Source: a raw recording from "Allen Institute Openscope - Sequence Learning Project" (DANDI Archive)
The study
Head-fixed mice on a running wheel passively watch three 2 s greyscale natural movie clips (A, B, C) while two-photon microscopy images several visual cortical areas and depths. Sessions in random order come before and after training on the fixed sequence A-B-C. The collection was made to test whether cortical neurons come to predict a learned sequence, and whether this is common to several areas.

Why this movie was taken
It is one excerpt of many, not chosen for its content: repeats 369-379 of 500 in a training session, 37 min in, with 3 earlier training sessions on record. Awake female mouse 703102 (142 days, Cux2-CreERT2;Camk2a-tTA;Ai93), posteromedial visual cortex (PM), 179 µm deep. GCaMP6f in upper-layer excitatory neurons brightens when a cell fires. Left: fluorescence, fixed contrast. Right: same field as dF/F against each pixel's median in this clip, 0% black to +55% white; flickering speckle is noise. Single plane, 1.21 µm pixels, 142 frames over 59.32 s (about 0.42 s each, 4 raw frames averaged), smoothed; brief events are blurred and steady activity is hidden at right. Clips run back to back: A from -1.2 s, B 0.8, C 2.8, A 4.8, then every 2 s in that order. Recorded running speed is 0 cm/s throughout.

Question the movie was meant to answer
Which cells, if any, change in brightness, when, and is there any relation to the clips or their order?

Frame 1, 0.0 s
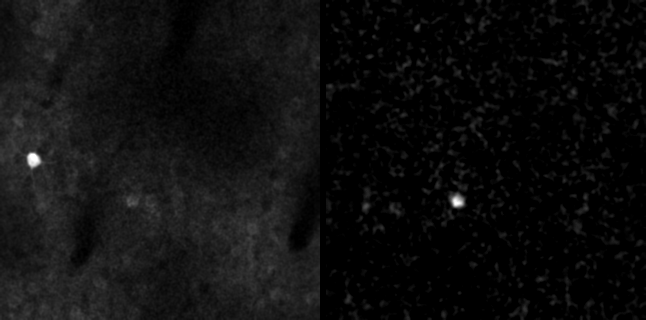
Upper-layer excitatory neurons of area PM, a higher visual area, carry GCaMP6f here. When one fires, calcium enters through voltage-gated channels, binds the sensor and brightens the soma within tens to hundreds of milliseconds; the signal then decays over several hundred milliseconds, so it reports recent spiking. These cells combine input from primary visual cortex and thalamus with local recurrent and feedback input, under inhibition from interneurons not labelled here. In other work, layer 2/3 cells fire sparsely to natural movies. After three sessions of A-B-C, the experiment asks whether firing follows a clip's content or its expected place in the order.

The network is now mostly quiet, with the mouse stationary and clip A 1.2 s old. One neuron near the middle of the field stands well above its own median in dF/F and matches a modestly bright soma at left, so it has probably just fired; its onset is not visible, and one frame cannot tie it to A. Its neighbours stay within noise. The brightest soma, toward the field's edge, shows no dF/F rise: it may hold high calcium steadily or overexpress sensor, and display saturation could hide changes in the left panel. Dark streaks are probably blood vessels, which lack sensor; the broad dim region may be shadowed by a vessel above.

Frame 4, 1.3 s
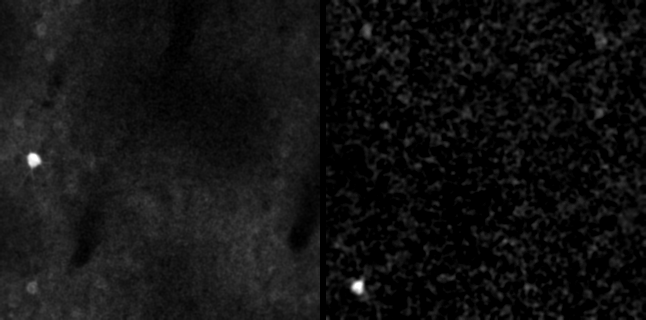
Activity is passing between separate PM neurons rather than spreading through one cluster. The middle neuron stays bright until 0.4 s, then returns to near its median by 0.8 s, so its firing probably stopped late in clip A and calcium extrusion and buffering let GCaMP6f dim. A second neuron, at the far upper left, rises by 0.4 s, remains bright at 0.8 s and is nearly gone at 1.3 s. A weaker one near the opposite edge peaks at 0.4 s and fades alongside it.

A fourth neuron, near the lower left edge, is dark at 0.8 s, as clip B begins, and bright at 1.3 s. It may be driven by B's onset or opening images, but spontaneous firing fits equally well until later repeats are seen. Such brief, staggered transients suit cells tuned to different moments of a clip, without showing that they are or that one excites the next. The brightest soma remains unchanged.

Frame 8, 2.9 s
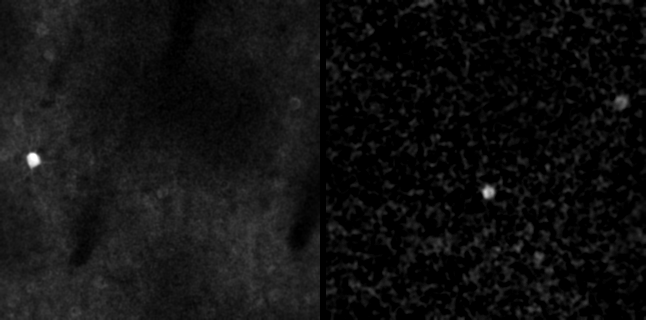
During clip B, firing keeps moving between scattered PM neurons, each active for a few hundred milliseconds. The lower-left neuron dims through 2.1 s, flickers up weakly at 2.5 s and is gone by 2.9 s. A neuron right of centre in the lower field rises by 1.7 s, stays bright at 2.1 s and is fading at 2.5 s. Two others brighten by 2.1 s, one lower left of centre and one at the left edge; a third, farther right, peaks at 2.5 s.

Faint rings matching several of these cells appear in raw fluorescence, supporting somatic calcium that leaves the nucleus dim. The staggering probably reflects sparse coding, with inhibition and adaptation keeping bursts short.

At 2.9 s, a neuron near mid-field and a weaker one toward the right edge have brightened. Clip C is only 0.1 s old, so visual latency and frame averaging leave late B drive, C onset, anticipation and spontaneous firing all possible; repeats must separate them.

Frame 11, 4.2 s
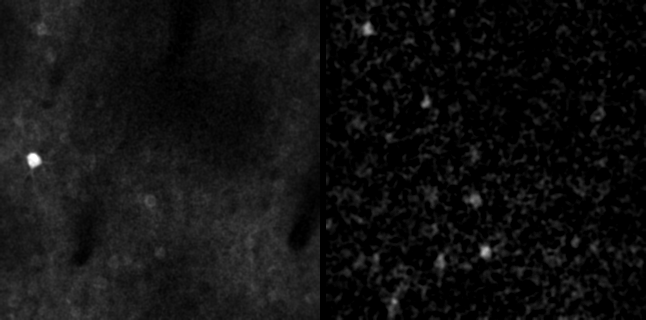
Clip C now recruits a changing set of PM neurons, in two bursts of activity with a lull between. By 3.4 s, 0.6 s into C, the neuron first seen at mid-field has almost faded. The brightest cell is its close lower-left neighbour, a separate ring in raw fluorescence, so firing has changed hands locally. Three scattered cells brighten with it.

By 3.8 s all four are near their medians, as expected if spiking stopped and GCaMP6f decayed within one frame interval. Shared inhibition or a weakly driving passage of C could explain the lull; a small axial shift is less likely, since the raw field looks much the same.

At 4.2 s the neighbour fires again, more weakly, alongside cells in the lower field, one above mid-field and one at the far upper left. That last is at the same place as the neuron active from 0.4 s, late in A, so its firing is probably not confined to one clip. Only repeats of C can test timing.

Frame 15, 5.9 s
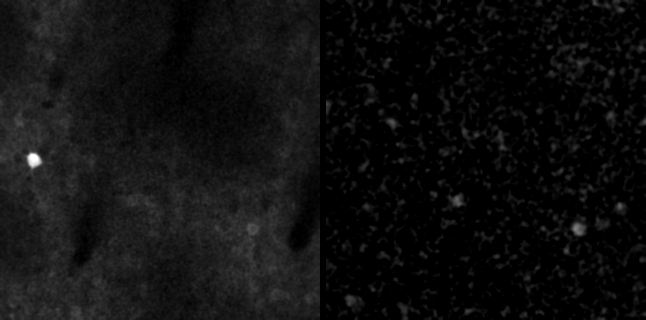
Within about 0.2 s of the change from clip C to clip A, a new group of PM neurons takes over. Late in C, at 4.6 s, a neuron at the left edge and one in the lower right field are brightest, while most cells active at 4.2 s have dimmed. By 5.0 s two adjacent neurons at the lower edge, one in the upper left field and one near the right edge have brightened. All four persist at 5.5 s, when the upper-left cell is strongest; its ring and those of the adjacent pair also show in raw fluorescence. The bright soma holds its position, so movement into view is unlikely.

Shared drive from A's onset or opening images could explain this joint rise; frame averaging leaves anticipation possible, and chance remains open.

By 5.9 s this group is near baseline, and a lower-right neuron, faint at 5.5 s, and a weak mid-field one are active. The lower-right cell also fired late in B at 2.5 s, so it is not tied to one clip. A is 1.1 s old, near its age at 0.0 s, and the mid-field cell lies where one fired then, so it is probably a repeat of that response.

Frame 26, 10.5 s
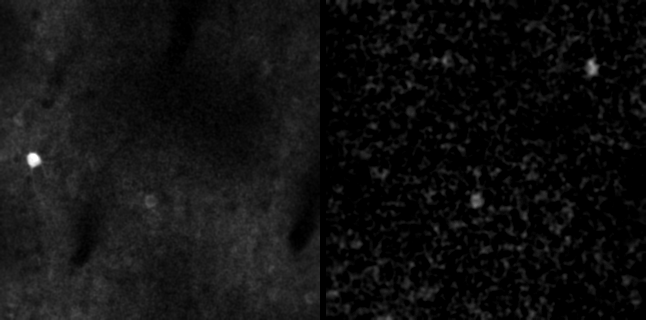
Several firing patterns from the first cycle recur one A-B-C cycle later, the first good hint that some PM neurons are tied to the clips. At 6.7 s, late in A, the far upper-left neuron is strongly bright, as at 0.4-0.8 s. At 8.0 s, 1.2 s into B, the right-of-centre neuron of 1.7-2.5 s fires strongly again. At 8.8 s, as B gives way to C, the mid-field neuron lights up. At 9.3 s, 0.5 s into C, its close lower-left neighbour joins it, then outlasts it, repeating the order and timing of 2.9-3.4 s.

The neighbour's response is about three times larger than in the first showing, and it fades without the earlier lull, staying weakly active at 10.5 s. Its ring is distinct in raw fluorescence. A recurring visual drive whose gain varies would fit; for the mid-field onset, late B drive or anticipation also remain possible.

Other activity is less selective. B at 7.6 s is nearly silent, then two lower-edge neurons fire at 8.4 s. The lower-right neuron active late in B at 2.5 s and in A at 5.9 s returns weakly then, so it probably responds to both clips. Two cycles cannot exclude chance.

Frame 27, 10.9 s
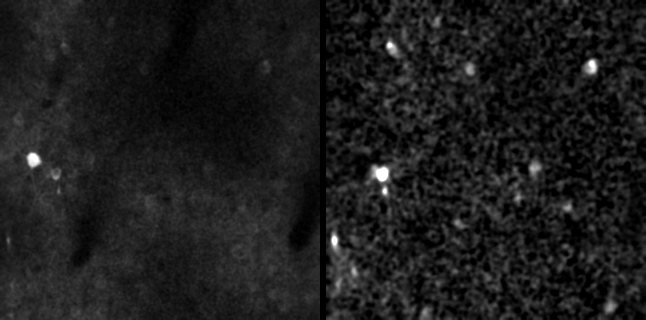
A broad, abrupt change reaches PM just as clip C gives way to A, most likely a brief synchronous rise in calcium across neurons and neuropil. The strongest signal is a ring-shaped soma just beside the steadily bright cell, dark at 10.5 s and now at the top of the dF/F range, with a small spot below it that is probably a dendrite. A narrow structure at the left edge, an upper-left neuron and several weaker cells appear too. The upper-right neuron, already active late in C, brightens further, while the mid-field neighbour fades.

The whole field brightens by about 7%, in dim and bright tissue alike. A small axial shift could expose new cells, but should also blur or dim others; the cells visible before stay as sharp and bright, and vessels and the bright soma hold their places. Movement is therefore the weaker explanation, though a fluctuation in illumination may add to the background rise.

A is about 0.1 s old, early for a full onset response, so a spontaneous or internally driven burst is possible. Some GCaMP6 mouse lines show brief epileptiform events, rarely this genotype (PMC5604087); one event cannot be classified. The upper-left neuron is not the one active at 5.0 s.

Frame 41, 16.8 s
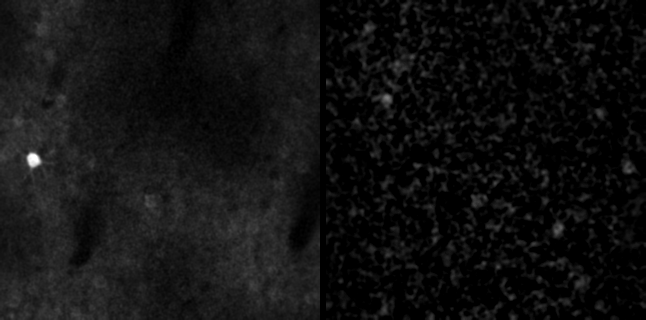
The surge at 10.9 s dies away over about a second, and PM then takes up its clip-related firing for a third cycle. The ring-shaped soma is still bright at 11.4 s and nearly gone by 11.8 s, when the process below it lingers; such graded fading suits GCaMP6f decay better than tissue slipping in and out of focus. At 11.4 s, 0.6 s into A, the upper-left neuron of 5.0-5.5 s fires again. The lower-right neuron bright at 11.8 s is not the one active at 5.9 s.

B's opening at 13.0 s is nearly silent. In B's second half the right-of-centre neuron fires at 13.9 s, and at 14.3 s neurons at the left edge and lower-left corner are active, as both were at 8.4 s.

The local sequence then returns. The mid-field neuron is bright at 14.7 s and still lit at 15.1 s, 0.3 s into C, when its close lower-left neighbour is already intense. The neighbour dips at 16.0 s and rises again at 16.4 s, like its double response in the first C, so two passages of C may drive it. For the first cell, late B images, C's onset and anticipation cannot be separated, because frame averaging spans the change. At 16.8 s, as A begins, activity is weak.

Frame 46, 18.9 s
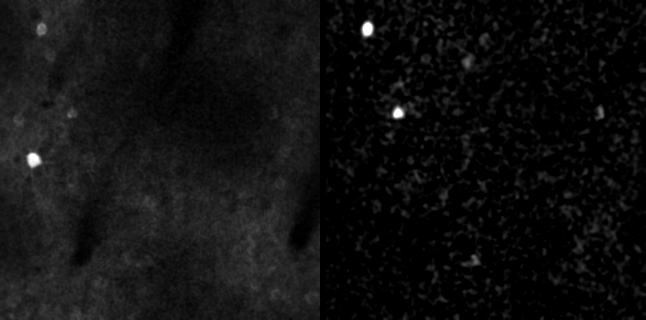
PM now appears to replay much of its earlier response to clip A, so firing seems tied to particular moments within the clip. At 17.2 s, 0.4 s into A, an upper-left neuron, an adjacent pair at the lower edge and a cell near the right edge brighten together, the same four as at 5.0 s. The pair and the upper-left cell were at or near baseline at 16.8 s, which favours visual drive over anticipation. A lower-right neuron is faintly active at 17.7 s, and the mid-field cell of 0.0 and 5.9 s is bright at 18.1 s, 1.3 s into A. By 18.5 s the far upper-left neuron is strongly bright, the late-A cell of 0.4 and 6.7 s.

A separate upper-left soma, just above the one at 17.2 s, strengthens through 18.9 s. B is then only 0.1 s old, so the images at the end of A probably drive it; a rise needs fresh spiking, which slow GCaMP6f decay cannot supply.

No field-wide surge recurs with this showing of A, so the one at 10.9 s was not a regular response to A's onset.

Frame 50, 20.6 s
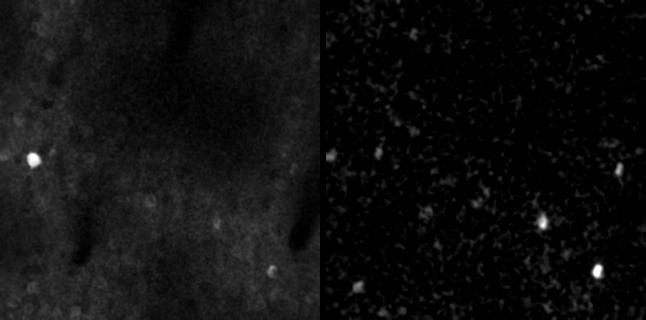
PM again responds sparsely early in clip B, then recruits a scattered group in its second half, which strengthens the case for locking to moments within the clip. The late-A upper-left neurons switch off first. One disappears between 18.9 and 19.4 s, while the far upper-left cell fades to baseline by 20.6 s, as expected when their drive ends and GCaMP6f decays.

After only weak activity, at 20.2 s, 1.4 s into B, a neuron right of centre, one lower left of centre and one near the lower-left edge brighten, alongside a much stronger lower-right neuron whose ring is distinct in raw fluorescence. The right-of-centre cell fired at 14.3 s, 1.5 s into the previous B; it is a near neighbour of the cell active at 1.7-2.5 and 13.9 s, which stays silent this time. The lower-left pair of positions matches cells of the first B at 1.3-2.5 s. The right-of-centre cell persists at 20.6 s, while the lower-right one weakens.

A right-edge neuron appears by 20.6 s, before C begins, so late B drive or anticipation remains possible.

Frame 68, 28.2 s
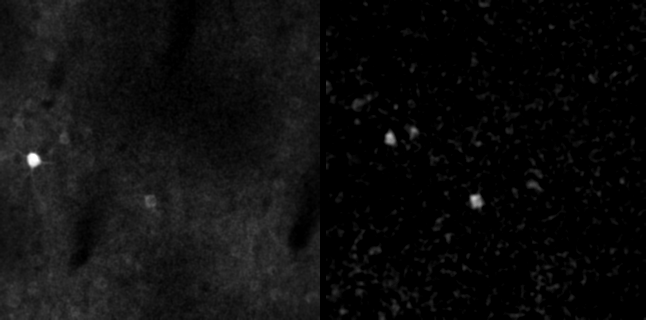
PM repeats its local firing at the B-to-C change, good evidence that these neurons follow moments in the movie sequence. In the earlier C the mid-field neighbour peaks at 21.5 s, 0.7 s into the clip, its largest response so far, although its usual leader is barely active. In the next, the leader is lit at 26.9 s, 0.1 s into C, and the neighbour is intense by 27.3 s, fading through 28.2 s. The variable amplitudes suggest that brain state or local inhibition scales a recurring drive.

At 23.1 s, 0.3 s into A, one cell of the early-A lower-edge pair fires, beside a different partner; the upper-left cell of 5.0 s stays silent. The bright upper-left neuron then is another cell, active since 21.9 s, late in C. From 24.0 s, 1.2 s into A, the mid-field cell of 18.1 s fires strongly. B at 25.7 s is again almost silent.

Selectivity is incomplete: the recurring lower-edge cell fires again at 26.5-26.9 s, late in B, and one upper-left neuron is active both late in A (24.4-24.8 s) and late in C (28.2 s), so some cells probably respond to features the clips share, or fire spontaneously.

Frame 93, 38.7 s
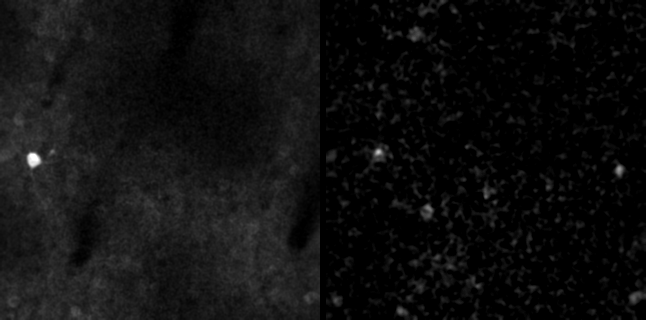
PM's coupling to the clips persists, but its links are looser than a cell-to-cell chain. The mid-field neuron's lower-left neighbour fires very strongly from 33.2 s, 0.4 s into C, fading through 34.5 s, although its usual leader was not clearly active at 32.8 s. This weakens any idea that one cell drives the other; separate visual inputs to each fit better, though brief leader activity could fall between frames.

Other phases recur. The recurring lower-edge cell and a partner fire early in A at 29.0-29.4 s, a lower-right neuron fires 1.0 s into A (35.8 s), B's opening is nearly silent (37.0 s), and the right-of-centre cell fires strongly 1.1 s into B (37.9 s). At 34.9 s, as A starts, the early-A group is not yet active, and at 35.3 s its upper-left cell is weakly lit, which favours visual drive over anticipation.

At 38.7 s, just before C, right-edge and lower-left-of-centre neurons are active, the first as at 20.6 s and the second as at 32.8 s, with the mid-field leader perhaps weakly beginning. A small structure just above and beside the brightest soma is lit as well. It lies about 25 µm from the 10.9 s ring, so it belongs to another cell, and it was also active late in B at 32.4 s.

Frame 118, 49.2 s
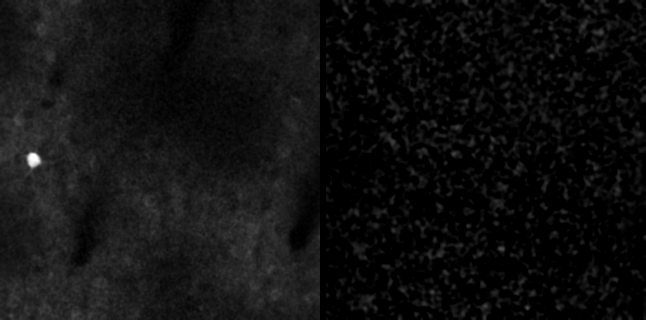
PM still steps through much the same firing order with each A-B-C cycle, which supports locking to moments within the clips. At 45.0 s, 0.2 s into C, the mid-field leader fires strongly and alone; at 45.4 s its lower-left neighbour has taken over, with a clear ring in raw fluorescence. The neighbour is almost dark at 45.9 s and weakly active again at 46.3 s, when a lower-field neuron also fires. It had two peaks in the previous C too, at 39.5 and 40.4 s, and both responses are smaller than at 33.2 s. In A, a lower-right and a mid-field neuron are active at 48.0 s, and the far upper-left cell from 48.4 s, phases at which they fired before. The early-A group is at best weakly present at 47.1 s.

B's opening is silent again at 43.3 s and at 49.2 s, when even the strong mid-field cell of 48.4 s has gone dark. Those images probably drive these cells poorly, perhaps with added inhibition; the fixed order cannot exclude an effect of position.

The small structure beside the brightest soma returns at 44.6 s, late in B as at 38.7 s, so stimulus-driven calcium explains it better than movement.

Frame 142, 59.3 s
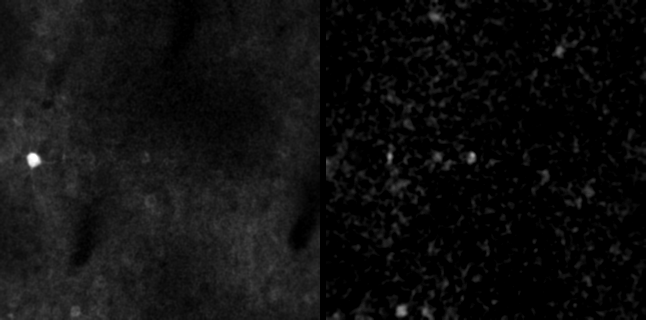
PM ends the clip still following clip timing. The lower-edge neuron of the early-A group fires 0.6 s into A at 53.4 s and again 0.5 s into A at 59.3 s, now with the partner seen at 23.1 and 29.0 s rather than the one at 5.0 s. Only part of the early-A group is evident, so recruitment probably varies with brain state or local inhibition.

Other phases also recur. At 50.5 s, late in B, the left-edge neuron fires strongly, as late in earlier Bs. In C a lower-field neuron stays intense from 51.3 to 52.6 s while the mid-field neighbour again shows two peaks. The mid-field late-A neuron fires strongly 1.5 s into A (54.3 s), B is nearly silent at 55.5 s, and a lower-right neuron with a clear ring is brightest late in B (56.4 s). At 57.2 s, 0.4 s into C, the neighbour is active beside its fainter usual leader.

At 54.7 s, late in A, one upper-left soma brightens intensely, with its dendrites, while most of the field stays dark. It is the neuron active late in A at 24.4-24.8 s, about 45 µm from the 10.9 s ring, which does not visibly fire again.

These repeats support drive by particular images, but with A-B-C always fixed, content and learned expectation cannot be separated here.

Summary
Upper-layer excitatory neurons of PM fire sparsely. Most are active for a fraction of a second to about 1.5 s, and different scattered cells carry different moments of the movie. GCaMP6f follows this as somatic calcium rises with spiking and is then cleared. Input shared along the visual pathway, shaped by inhibition, probably sets the timing.

The clearest cell is the mid-field neighbour neuron. It fires in all ten showings of C, first brightening within about 0.7 s of C's onset, and is otherwise almost silent. Others recur too: an upper-left cell early in A (5.0, 17.2 s), a mid-field cell 1.1-1.6 s into A in at least eight of ten showings (0.0, 18.1, 54.3 s), a right-of-centre cell about 1 s into B (1.7, 8.0, 37.9 s) and a left-edge cell late in B (14.7, 26.5, 50.5 s). Recruitment and amplitude vary between cycles. At 10.9 s the whole field brightened by about 7% and several cells lit up, fading over a second. Existing cells stayed sharp, so a brief synchronous calcium event is likelier than tissue movement. The brightest soma never visibly changed.

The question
Which cells change, when, and whether this relates to the clips is answered clearly. Of the 48 most often active sites, about two thirds keep a consistent place in the 6 s cycle beyond chance, and the mid-field neighbour does so ten times out of ten.

This movie alone cannot show whether order matters, since content, preceding clip and learned expectation are confounded. A random-order excerpt from the same mouse, before any training, bears on it. Cells matched by position show the neighbour firing in all 11 showings of C, whether A, B, C or grey came before, and not otherwise. The mid-field late-A cell fires in all six As. The neighbour's usual leader is weaker there, but becomes active around the end of B in seven of seven cases, whatever follows. Late B images, rather than anticipation of C, therefore best explain its firing near the B-to-C change. For these three cells content suffices; that mouse was running fast, unlike here, and random-order sessions after training are needed to find learned changes.

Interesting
1. The C-locked neuron keeps its timing but varies its gain. Its peak dF/F is about 0.3 at 3.4 s, 1.0-1.7 from 9 to 34 s and 0.3-0.6 from 39 s. Five showings have a dip and a second peak 1.4-1.6 s into C (4.2, 16.4, 40.4, 46.3, 52.2 s), and double peaks also appear in the random-order excerpt, so two passages of C probably each drive it. In V1, responses to repeated movies likewise keep precise timing while gain changes over weeks (PMC8397750). The pattern is clear, the cause of the gain change uncertain; pupil size and axial position would help.

2. Close neighbours prefer different clips. The late-A cell lies about 23 µm from the C-locked one, and the leader, active at the end of B, about 16 µm. This fits the largely intermingled tuning of mouse V1, where similarity is only weakly clustered (PMC4974656). The random-order excerpt supports it; averaging all 500 repeats would secure it.

3. B's opening finds few cells active (13.0, 37.0, 49.2 s), about two sites against six or seven just after C's onset. A similar trough comes about 1 s into A, so it is not unique to B, and one upper-right neuron fires weakly there (13.5, 25.2, 37.4 s). Those images probably drive this sample poorly; added inhibition is a guess, testable by imaging interneurons while B follows other clips.

